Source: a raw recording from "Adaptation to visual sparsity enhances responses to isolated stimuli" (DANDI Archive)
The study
The authors use two-photon imaging of genetically targeted optic-lobe neurons in living, head-fixed Drosophila shown light and dark patterns. They ask whether and how responses depend on stimulus sparsity, that is, whether contrast changes are rare and isolated or dense. The optic lobe is built of repeating columns; neighbouring columns serve neighbouring points of the visual field.

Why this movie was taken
It is one of many recordings across cell types and flies, not chosen for what it shows, so it may be uneventful. Mi1 neurons (ON-pathway medulla cells) express GCaMP6f (brighter = more calcium) in a female, 2-7 days old (+;UASGC6f;R19F01). One plane, 930 nm excitation. Top: fluorescence. Bottom: difference from each pixel's median in this clip (grey none, white brighter, black dimmer). One minute, starting 1.3 min into a 7 min recording; 195 frames, each averaging 4 raw frames, about 0.31 s apart at the stated 13 frames/s (the file also carries a conflicting 3). Background subtracted, smoothed, fixed contrast. Stimuli and their times are not recorded; no scale; orientation may be rotated or mirrored. Speckle is photon noise; paired black and white edges may be tissue motion; faint stripes may be stray stimulus light.

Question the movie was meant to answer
Does calcium in Mi1 neurons change during visual stimulation, and if so when, where and in which direction?

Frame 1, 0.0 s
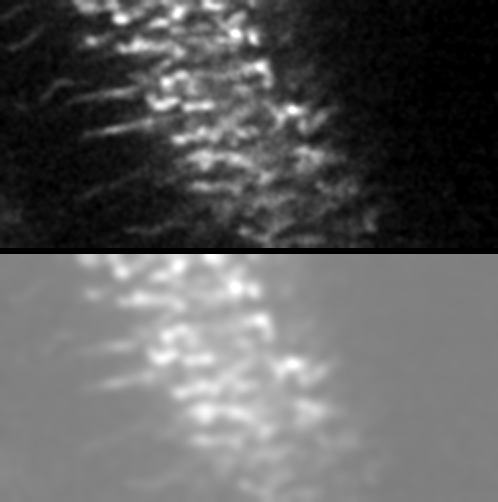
Mi1 neurons occur once per medulla column, so neighbouring cells report on neighbouring points of the visual field. From other work, photoreceptors hyperpolarise the lamina cell L1 when light increases. This relieves Mi1 of glutamatergic inhibition, and Mi1 depolarises, takes in calcium, and passes a cholinergic ON signal to the motion-detecting T4 dendrites in layer M10. Its arbors branch mainly in M1, M5 and M9/10. The experiment asks how this calcium signal follows contrast changes that are isolated or dense; GCaMP6f reports it, with some lag.

Here the Mi1 arbors form a slanting band of knotted, roughly parallel processes, a repeat that fits the columns. Thin neurites enter from one side, probably fibres leading to cell bodies. I cannot assign layers with confidence.

The Mi1 population starts in a high-calcium state. Nearly every arbor, and more weakly the thin neurites, lies above its own median for the clip, so the difference panel almost repeats the anatomy. There are no paired dark edges, which argues against simple sideways motion, though a focus shift remains possible. Such a shared elevation would suit a widespread ON stimulus, but one frame cannot show when it began or whether light caused it.

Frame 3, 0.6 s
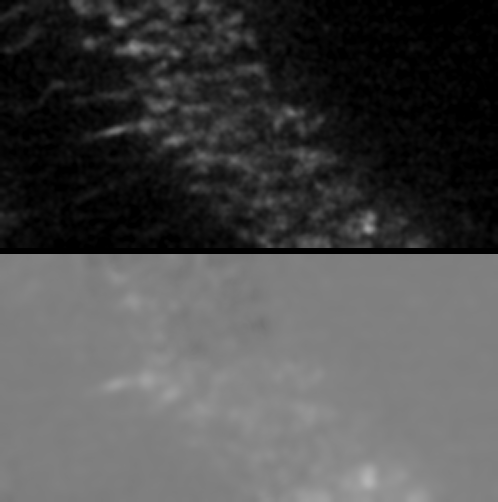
The Mi1 population is coming down from its high-calcium state, and not all columns do so together. Most arbors lose much of their signal within 0.3 s and are near their medians by 0.6 s, a few slightly below. This is about as fast as GCaMP6f can report, so calcium entry probably dropped sharply while pumps and buffers cleared the rest.

Mi1 arbors at the far lower end of the band do the opposite. The outermost knot, only about 2.5 times its resting level at first, flares to about 11 times rest at 0.3 s, then fades but stays above median. The elevation in my first frame was therefore graded, highest in the middle columns and lowest at this end, like the crest of a wave already moving down the band. One neurite and the arbor knot it joins also remain elevated as their neighbours fall. Opposite changes in different columns make a uniform focus shift unlikely as the main cause.

Because columns map visual space, a bright feature moving or appearing at successive places could explain the staggered timing, but with no stimulus record that is a guess.

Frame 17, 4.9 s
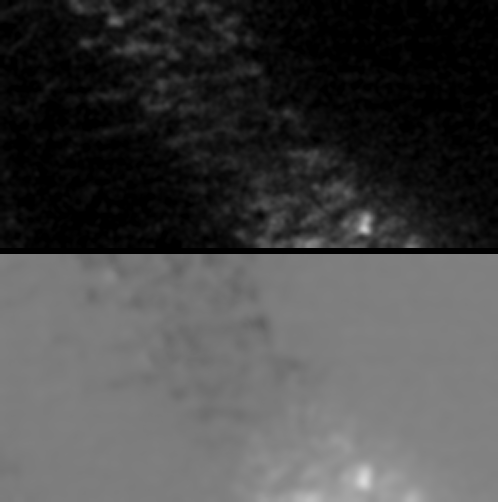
The Mi1 population falls quiet for several seconds, apart from one small local event, then one group of neighbouring columns switches on alone. By 1.2 s the late-firing lower end and the lingering neurite with its knot have lost most of their excess calcium. At 1.5-1.8 s a single far-side knot in the middle columns brightens again, to about 2.4 times rest, and fades within about 0.6 s. Its neighbours hardly join in, so this is a local second calcium rise rather than part of a wave; a small bright spot or a delayed response of that cell could cause it. The rest of the band stays slightly below median until 4.6 s. I read this as Mi1 near rest rather than actively inhibited, since active periods in the clip would lift the median.

Between 4.6 and 4.9 s, calcium rises steeply in the lower-end arbors, strongest in the knot that flared at 0.3 s, and fades out into adjoining columns. Arbors farther up the band stay low, with no clear extra dip that would suggest surround inhibition. Rising in place without matching dark edges, this looks like calcium entry, not movement. Brightening of only part of the visual field would probably produce it, through local relief from L1's inhibition. Whether it will spread along the columns is not yet visible.

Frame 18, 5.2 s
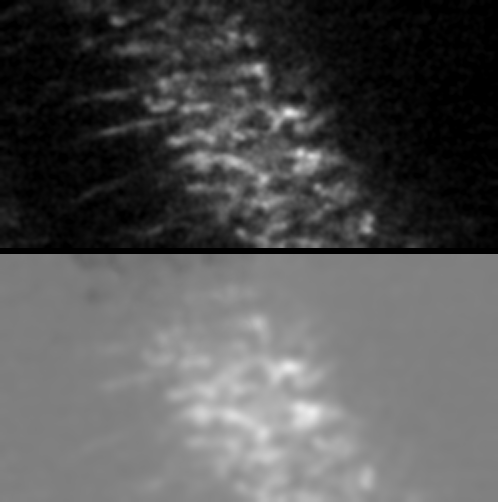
Mi1 activity now spreads along the band, answering what was left open at 4.9 s. Within 0.3 s, calcium rises sharply in the middle columns, which had been at or below median, while the knot that led at the lower end loses signal, though it stays above median. Arbors at the far upper end remain near or slightly below theirs. The active zone has therefore both widened and shifted its peak up the band.

Arbors on both sides of the band brighten together, and several thin neurites joining it rise weakly, suggesting that depolarisation and calcium entry reach much of each cell.

A bright edge or bar crossing the visual field would probably produce this by relieving successive columns of L1's inhibition. Spread between Mi1 cells is less likely, but cannot be excluded here. At 0.3 s the lower end fired last; now it fires first, perhaps reflecting opposite stimulus directions.

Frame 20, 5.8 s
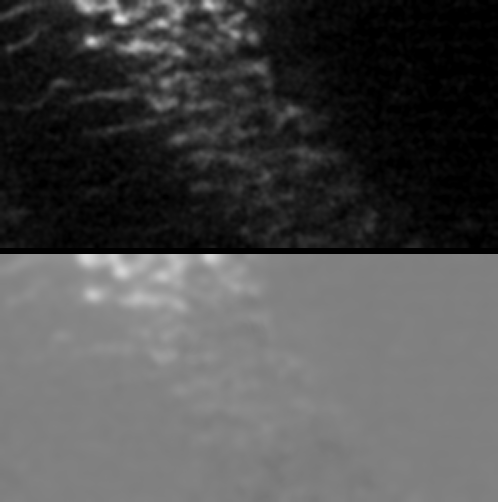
The Mi1 wave completes its passage along the visible columns and begins to die out. By 5.5 s the upper-end arbors, at or below median 0.3 s earlier, show the strongest calcium signal of this sweep, while the middle columns have lost most of theirs and the lower end is almost back to median. By 5.8 s the upper end is fading too, though still clearly elevated. The peak has thus travelled from lower to upper end between 4.9 and 5.5 s.

Neurites near the upper end brighten with those arbors as the lower ones dim, consistent with signals shared within individual cells. The wave does not weaken with distance, which makes passive spread between Mi1 cells less likely and favours a moving bright feature. Its type stays open: a narrow bar would produce brief responses, but so could an edge, because Mi1 is known from other work to respond fairly transiently to sustained light.

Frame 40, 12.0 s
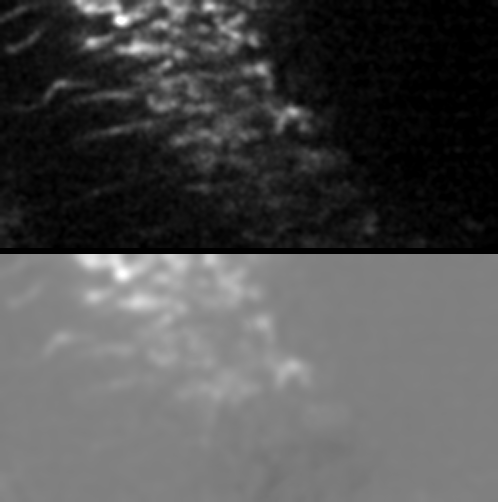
The Mi1 population rests for about five seconds, then its upper and middle columns switch on while the lower end stays quiet. By 6.8 s the last excess calcium has cleared, and in every frame examined to 11.1 s the arbors sit slightly and evenly below median, supporting the earlier reading of rest rather than fresh inhibition.

By 12.0 s calcium has risen steeply from the upper end to the middle of the band. Arbors on both sides and the thin neurites rise with it, again as if much of each cell were engaged. Activity stops partway down; the lower-end arbors are no darker than at rest, so surround suppression is not evident.

At 4.9 s the lower end led, but now it lags or is not recruited. A bright feature crossing the other way, as suspected at 0.3 s, would probably explain this. A stationary bright region would too, unless activity next moves down the band.

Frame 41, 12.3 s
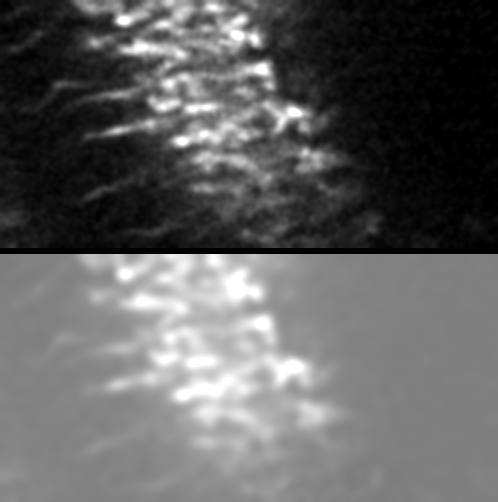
The Mi1 wave is now travelling down the band, opposite to the 4.9-5.5 s sweep. Within 0.3 s, calcium rises sharply in the middle columns, on both sides of the band, and begins to rise weakly in arbors toward the lower end that were at rest. The knots at the extreme upper edge have already lost part of their signal, although most upper arbors remain high and some are still rising.

The thin neurites hand over in the same order: the uppermost fade, a middle one strengthens, and fainter ones appear lower down. This fits successive Mi1 cells depolarising and taking in calcium, each along much of its length.

The shift weakens the stationary-region explanation I left open at 12.0 s. A bright edge or bar moving the other way, releasing columns from L1's inhibition in reverse order, is now more likely. That the same columns fire in either order suggests Mi1 reports local brightening rather than direction; T4 is known to compute direction downstream.

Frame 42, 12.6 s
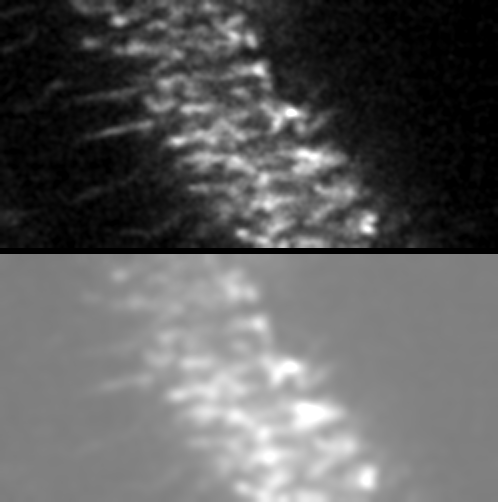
The Mi1 wave reaches the lower end of the visible band, completing a sweep opposite to the earlier one. Within 0.3 s, lower-end arbors that had only begun to respond gain calcium strongly, including an outer knot at the edge, while the upper columns lose most of their excess. Both sweeps cross these columns in roughly 0.6 s, as a bright feature moving at similar speed in either direction would probably produce. This further weakens the stationary-region explanation. The tissue shifts slightly, too little to explain these opposite changes.

Arbors on the side away from the neurites stay elevated longer than those at the same level on the neurite side. From the middle columns down, they also began to rise later, so slower clearance alone would not explain the difference. More probably the columns cross the slanting band at a tilt, so that arbors at the same level belong to different columns; the timing of this wave changes smoothly along just such an oblique axis.

The lower neurites dim while the lower-end arbors strengthen. With tilted columns this still fits the handover seen at 12.3 s, because those fibres would serve columns farther up the band, already past their peak. Across the whole sweep, the neurites respond in order from uppermost to lowest.

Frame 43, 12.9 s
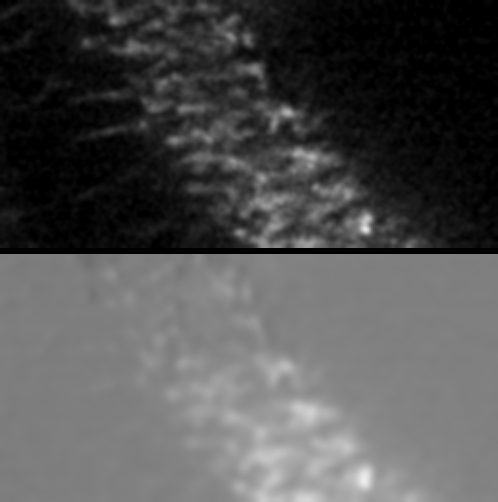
The Mi1 wave is leaving the visible columns, and calcium is falling in the order in which it rose. The upper arbors are almost back to median, the middle ones keep a modest excess, and the lower end remains highest although most of its arbors have also dimmed. Only a faint patch at the extreme lower edge still gains signal, so the front probably continues into columns beyond the field.

Lower arbors peaked and began falling within about 0.3 s, so calcium entry there was probably brief. Their excess then falls by roughly 40-60% per 0.3 s, as pumps and buffers clear it. A narrow bar or Mi1's own transient response to an edge would both give this.

In the middle columns, arbors away from the neurites still outlast those on the neurite side, as expected if columns cross the band at a tilt. Faint dark edges near the upper end indicate slight tissue movement, which cannot explain the graded, band-wide decline.

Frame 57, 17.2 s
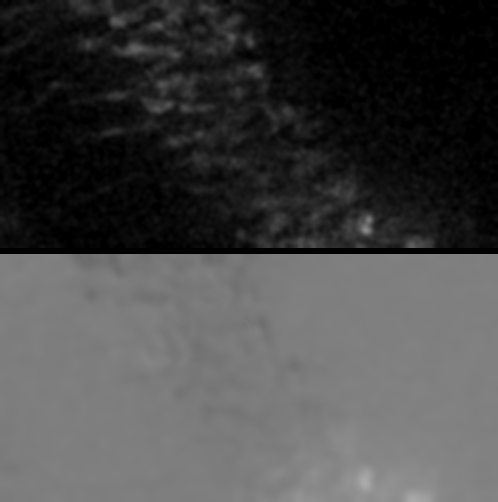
The Mi1 population finishes its second sweep, rests for about three seconds, then switches on again from the lower end. By 13.5 s the upper and middle columns have fallen slightly below median while the lowest arbors keep a trace of excess calcium, so clearance follows the order of activation. The band then stays low through 16.6 s, with one small exception: at 14.2 s the far-side knot that brightened alone at 1.5-1.8 s does so again, weakly, to about twice rest. Both events followed a downward wave by roughly 1.5 s, so they may be a late response of one cell or a small feature trailing the main one.

At 17.2 s calcium rises in the lower-end arbors, most in the knot that led at 4.9 s and in a patch at the extreme edge, and fades out toward the middle columns. Upper arbors remain near median; their fine light and dark edges suggest slight tissue movement. A bright feature entering from the same side as at 4.9 s is probable, but onward spread is not yet visible.

Arbors away from the neurites respond first at this onset, whereas they were last in the downward sweep. A reversal of order is what tilted columns predict, and neither slower clearance nor stronger calcium entry on that side would give it.

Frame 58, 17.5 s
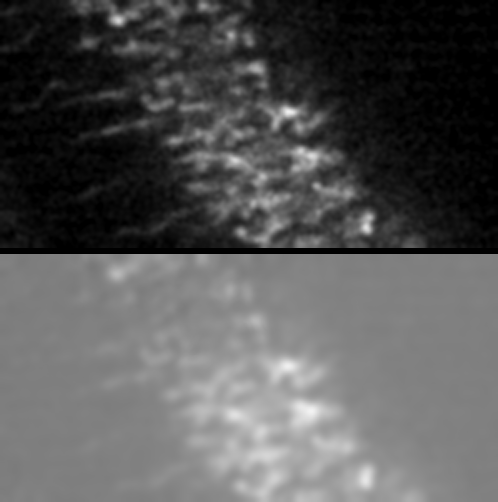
The Mi1 wave moves up the band a second time, repeating the order of the 4.9-5.5 s sweep. Within 0.3 s calcium rises steeply in the middle columns and in much of the lower end, while the extreme lower patch, among the first to respond, is already fading. The upper arbors, slightly below median before, rise modestly, including one knot near the top, so the front has probably just reached them. This repeat supports a bright feature returning from the same side.

The timing differs slightly from 5.2 s: the leading lower knot has gained calcium rather than lost it, and the upper end has begun to respond. With frames 0.3 s apart, this may be only a different sampling moment.

Far-side arbors in the middle columns form separate, spaced clusters, consistent with a columnar repeat, and are ahead of their neurite-side partners at the same level, with about twice the excess calcium. Tilted columns explain this as earlier arrival of the wave on that side. Several thin neurites rise weakly too.

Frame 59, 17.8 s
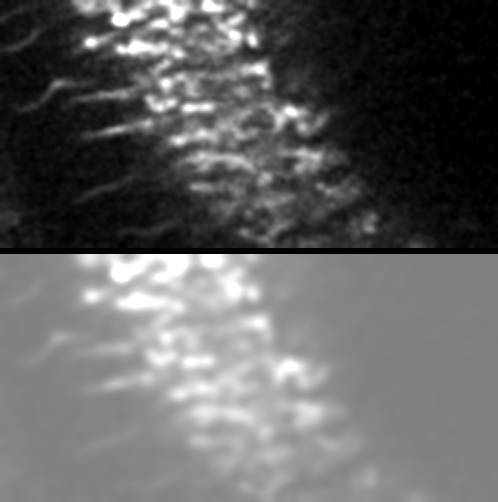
The Mi1 wave reaches the upper columns, completing a second low-to-high sweep, again in about 0.6 s. Within 0.3 s, the upper arbors go from a modest rise to the strongest fluorescence in the band, while the lowest arbors lose calcium. These opposite changes continue to favour a bright feature crossing the visual field.

In the middle columns, neurite-side arbors are still gaining calcium, whereas many far-side clusters have levelled off or begun to dim. The far side therefore leads in this direction but outlasted the neurite side in the opposite sweep at 12.6-12.9 s. Slower clearance or stronger calcium entry alone would not reverse that order. The timing maps of all three sweeps share nearly the same oblique axis, with the downward one a near mirror image of the two upward ones. Columns therefore very probably cross the slanting band at a tilt, and arbors I compared as level belong to different columns.

Upper and middle neurites strengthen strongly while the lowest has already levelled off, again a handover in the order of the arbors, here from low to high.

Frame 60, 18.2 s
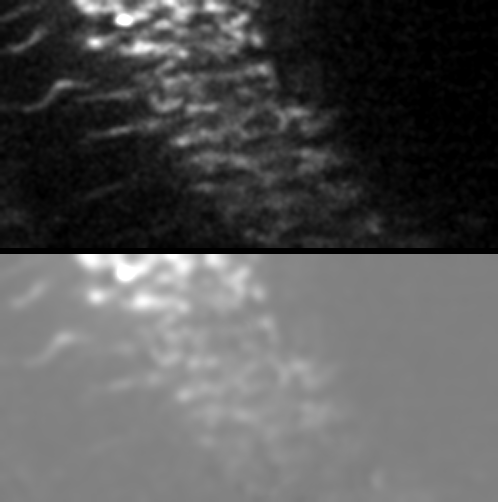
The Mi1 wave is passing off the upper end of the visible band, and calcium is falling behind it in the order it rose. Within 0.3 s the middle columns lose most of their excess on both sides and the lower arbors come close to median. The upper arbors stay strongly elevated, although many have begun to dim. So rapid a fall suggests calcium entry at each column was brief, as at 12.9 s. A slight tissue shift cannot explain this graded loss.

The neurites change in opposite directions. The uppermost fibre and the kinked one below it gain calcium, while the straight fibres joining the middle columns and the faint lower one fade. This further supports an ordered handover between cells. The kinked fibre lies farther from the arbors, though, so a delayed calcium rise toward the cell body could also contribute.

Both sides of the middle columns now decline, with the far side, which rose first, a little further along. That small lead again fits tilted columns.

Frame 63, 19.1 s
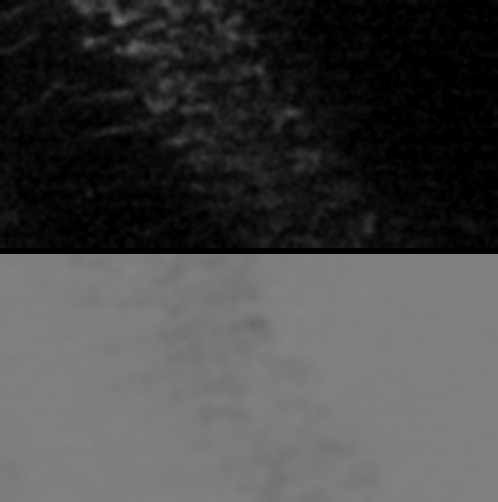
The Mi1 population clears the last of its second upward wave and returns to rest. Calcium still falls in the order it rose: the lower arbors are slightly below median by 18.5 s, the middle ones by 18.8 s, and a few upper arbors keep a small excess until then. By 19.1 s the whole band is low. The upper arbors lose most of their signal within 0.3 s, so calcium entry has probably stopped there while pumps and buffers remove the remainder. The slight dip resembles earlier rests, so it gives no good evidence of added inhibition.

The uppermost and kinked neurites fade with the upper arbors rather than outlasting them. This favours the handover between cells over the delayed rise toward cell bodies I raised at 18.2 s.

Matching stages of the downward activity (0.3 and 12.6 s) and of the upward sweeps (4.9 and 17.2 s) are each about 12.3 s apart, which suggests a repeating stimulus sequence rather than spontaneous firing.

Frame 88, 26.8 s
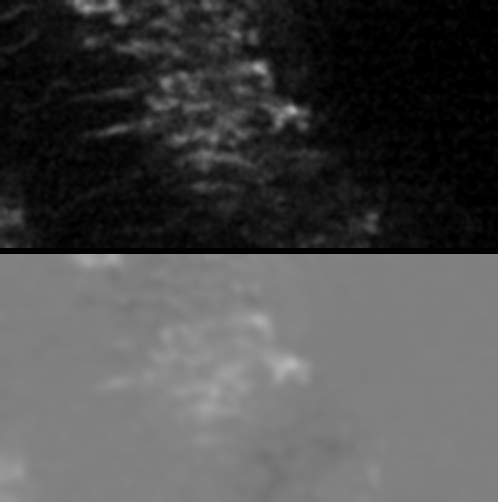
The Mi1 population rests through 22.8 s, then enters an active period with a different pattern. Calcium first rises weakly at 23.1-23.4 s. At 23.7 s it is clear in knots at the upper edge and in some middle arbors, but these fade as the lower arbors switch on at 24.3-24.9 s. Activity then appears in the middle columns at 25.2 s and the upper ones at 25.5-25.8 s, an order like an upward sweep but weaker, and this time the middle does not clear behind it. At 26.8 s the middle columns, their far-side clusters and one joining neurite are still elevated, most upper arbors have fallen nearly to median, and a separate knot at the extreme upper edge is bright.

Earlier responses cleared within about 0.6-0.9 s, so middle columns that stay at two to three times rest for about 1.5 s have probably had prolonged or renewed calcium entry. Several bright features, or a slower or repeating pattern, could explain this.

The 12.3 s repeat I proposed predicted a strong downward wave near 24.3 s; none came, so the sequence is not simply periodic. Visual drive remains likely.

A patch on the neurite side, beyond the lower arbors, brightens to four times rest or more from 25.2 s, together with the straight neurite. It also responded, more weakly, in the earlier sweeps. It is probably a cell body or fibre of the upper-middle columns.

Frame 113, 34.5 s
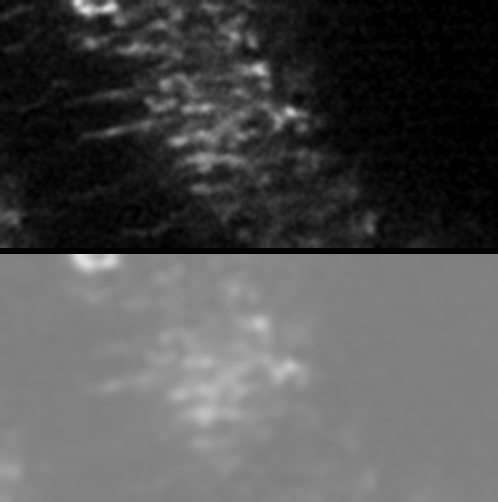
The Mi1 population stays active for the whole interval, with calcium rising and falling repeatedly in different columns rather than in isolated sweeps. Lower columns flare at 27.4, 28.3, 29.8 and 31.7 s. Upper and middle ones are active at 28.0 s, upper ones again at 28.9 s. By 32.0 s both ends are raised while the middle is below median; the lower end leads again at 33.2 s, then the middle recovers strongly by 34.5 s as the lower end weakens. Flares rise and decline within about 0.3-0.6 s, which favours renewed over prolonged calcium entry, the choice left open at 26.8 s.

Groups of neighbouring arbors act as zones that switch on together, but separate zones show no consistent order. A bar or grating drifting along the band at the speed of the earlier waves would make zones fire in sequence, so it is now unlikely. A denser pattern whose patches brighten at different places and times, relieving local groups of columns of L1's inhibition, would probably fit better. Faster movement, or movement across the imaging plane, would be missed. The middle dip does not fall below the resting level seen earlier, so it looks like a return to rest rather than darkening-driven inhibition.

The knot at the upper edge is now brightest and ring-like. It rose with the upper arbors in every sweep and still tends to vary with the nearest of them, so it is more probably an arbor than a cell body, even though other upper arbors rise little at this moment.

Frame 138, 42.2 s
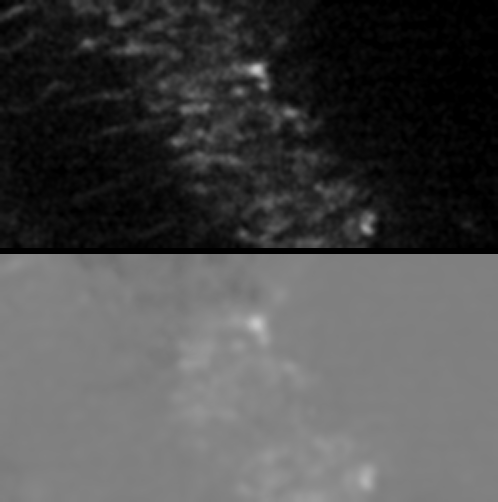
Mi1 columns keep switching on and off in changing zones, with no sustained rest. The lower columns flare at 35.1 s, the middle at 35.7-36.3 s, the upper end at 36.9-37.8 s, the middle again at 38.2 s while the lower end sits slightly below median, and the lower end at 38.8-39.7 s, joined by the upper end around a quiet middle. The strongest response of the interval comes at 40.3-40.6 s, when the middle columns and their far-side knots rise while both ends stay low. By 42.2 s lower and middle arbors are modestly elevated and upper ones have dipped.

Stretches of this look like short sweeps, but the order does not hold: zones do not follow one another with any consistent delay, as the earlier waves did. Patches of the visual field brightening in varying order, each briefly relieving its own columns of L1's inhibition, remain the likelier cause. Upper and middle arbors in their dips reach the resting level of the quiet periods but do not go below it, so inhibition by darkening is not shown.

The ring-like knot and the neurite-side patch both fade by 35.7 s, peak again at 36.9 s and are near rest at 42.2 s. They often rise together here, but each also follows its own neighbours, the knot the nearest upper arbor and the patch the straight neurite, and at 39.4 s the patch rises while the knot stays low. Calcium in two groups of cells explains this better than a focus shift.

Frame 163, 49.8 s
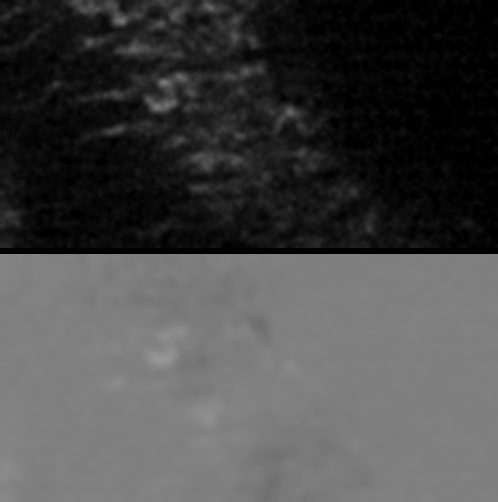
Mi1 columns keep trading activity, then almost the whole band falls quiet. The lower end is high at 42.5 s, the upper columns surge at 43.1 s with the looped cluster and its neurites, and at 43.4 s calcium is high at both ends around a quiet middle. Activity then weakens and mixes. By 47.4 s the middle columns dominate, at 48.3 s the lower end flares alone, and at 48.6 s activity lies in the middle to lower columns, plus a few arbors at the upper edge. By 49.8 s only one looped upper-middle cluster and faint neurites remain above median. Zones again switch in no fixed order, as patches brightening at different places and times would produce. One quiet moment cannot show whether stimulation has stopped.

The active zones run obliquely, with far-side arbors joined to neurite-side arbors lower down the band. The looped cluster and the far-side knot at a similar level vary almost independently: the knot flares at 42.2 and 47.4 s, the cluster at 43.1 and 49.8 s. The cluster instead goes with the upper far-side arbors, and the knot with the middle columns. This strongly supports tilted columns, which also predict that the far side leads upward sweeps and outlasts in downward ones, as seen.

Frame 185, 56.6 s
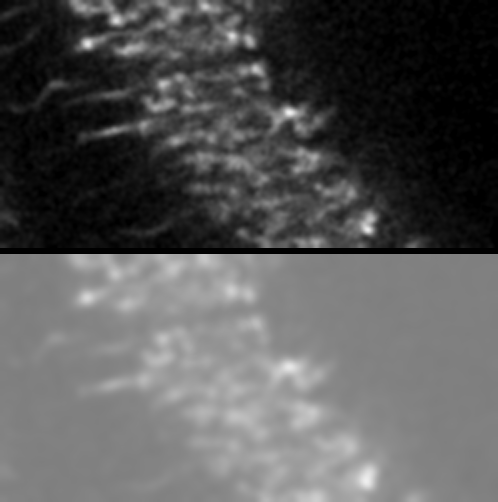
The Mi1 population leaves its patchy activity, rests, then takes up calcium across nearly the whole visible band. Activity rises in the lower columns at 50.5-50.8 s and in the middle ones at 51.1-51.4 s, so the quiet at 49.8 s was only a pause. It then weakens and persists mainly higher up until 53.5 s; by 54.5 s the band is evenly just below median, and still is at 55.4 s.

The new rise begins faintly in the middle and lower columns at 55.7 s. By 56.0 s every zone is well above rest, most strongly the upper-middle columns and their straight neurite, and at 56.6 s the lower end catches up and the whole band is elevated, along with most neurites. The same arbors were visible but dim at 55.4 s, so a focus shift is unlikely as the main cause. Zones far apart rise within one frame instead of in turn, and upper-middle columns stay high as others join, so this is not another isolated sweep. It probably reflects widespread brightening, or a broad or dense bright pattern, relieving many columns of L1's inhibition at once.

The looped cluster is high at 52.0 s while the far-side knots are weaker, again as tilted columns predict. Now they rise together.

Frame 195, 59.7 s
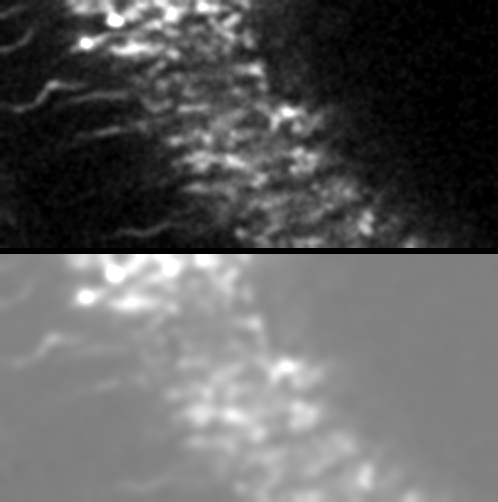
The Mi1 population stays active without returning to rest, while its columns trade peaks on top of a raised calcium level. Excess calcium averages about three to five times the resting level across the band, more than in the earlier patchy period, and no zone clears. Upper and lower-middle arbors dominate at 57.2-58.2 s. At 58.8 s calcium surges in the upper and upper-middle columns, including the looped cluster and its straight neurite, and in the lower-end knot, as the lower-middle arbors weaken. By 59.1 s the lower-middle arbors recover, and by 59.7 s the upper-middle ones have faded while the extreme upper arbors and kinked neurite are strong.

After an isolated wave, Mi1 lost roughly half its excess calcium every 0.3 s. To stay this high, ON drive must be renewed at about that rate or persist, as in the plateau Mi1 shows to steady light in other work (PMC6845231). The changing peaks mean the drive is not uniform. A dense, fast-changing bright pattern would suit both; direction and rhythm cannot be resolved in so few frames.

The looped cluster and the middle far-side knot tend to alternate again, as tilted columns predict. Across this minute, Mi1 calcium clearly rises and falls column by column, in isolated sweeps and then denser patterns; visual drive is probable but cannot be confirmed without stimulus times.

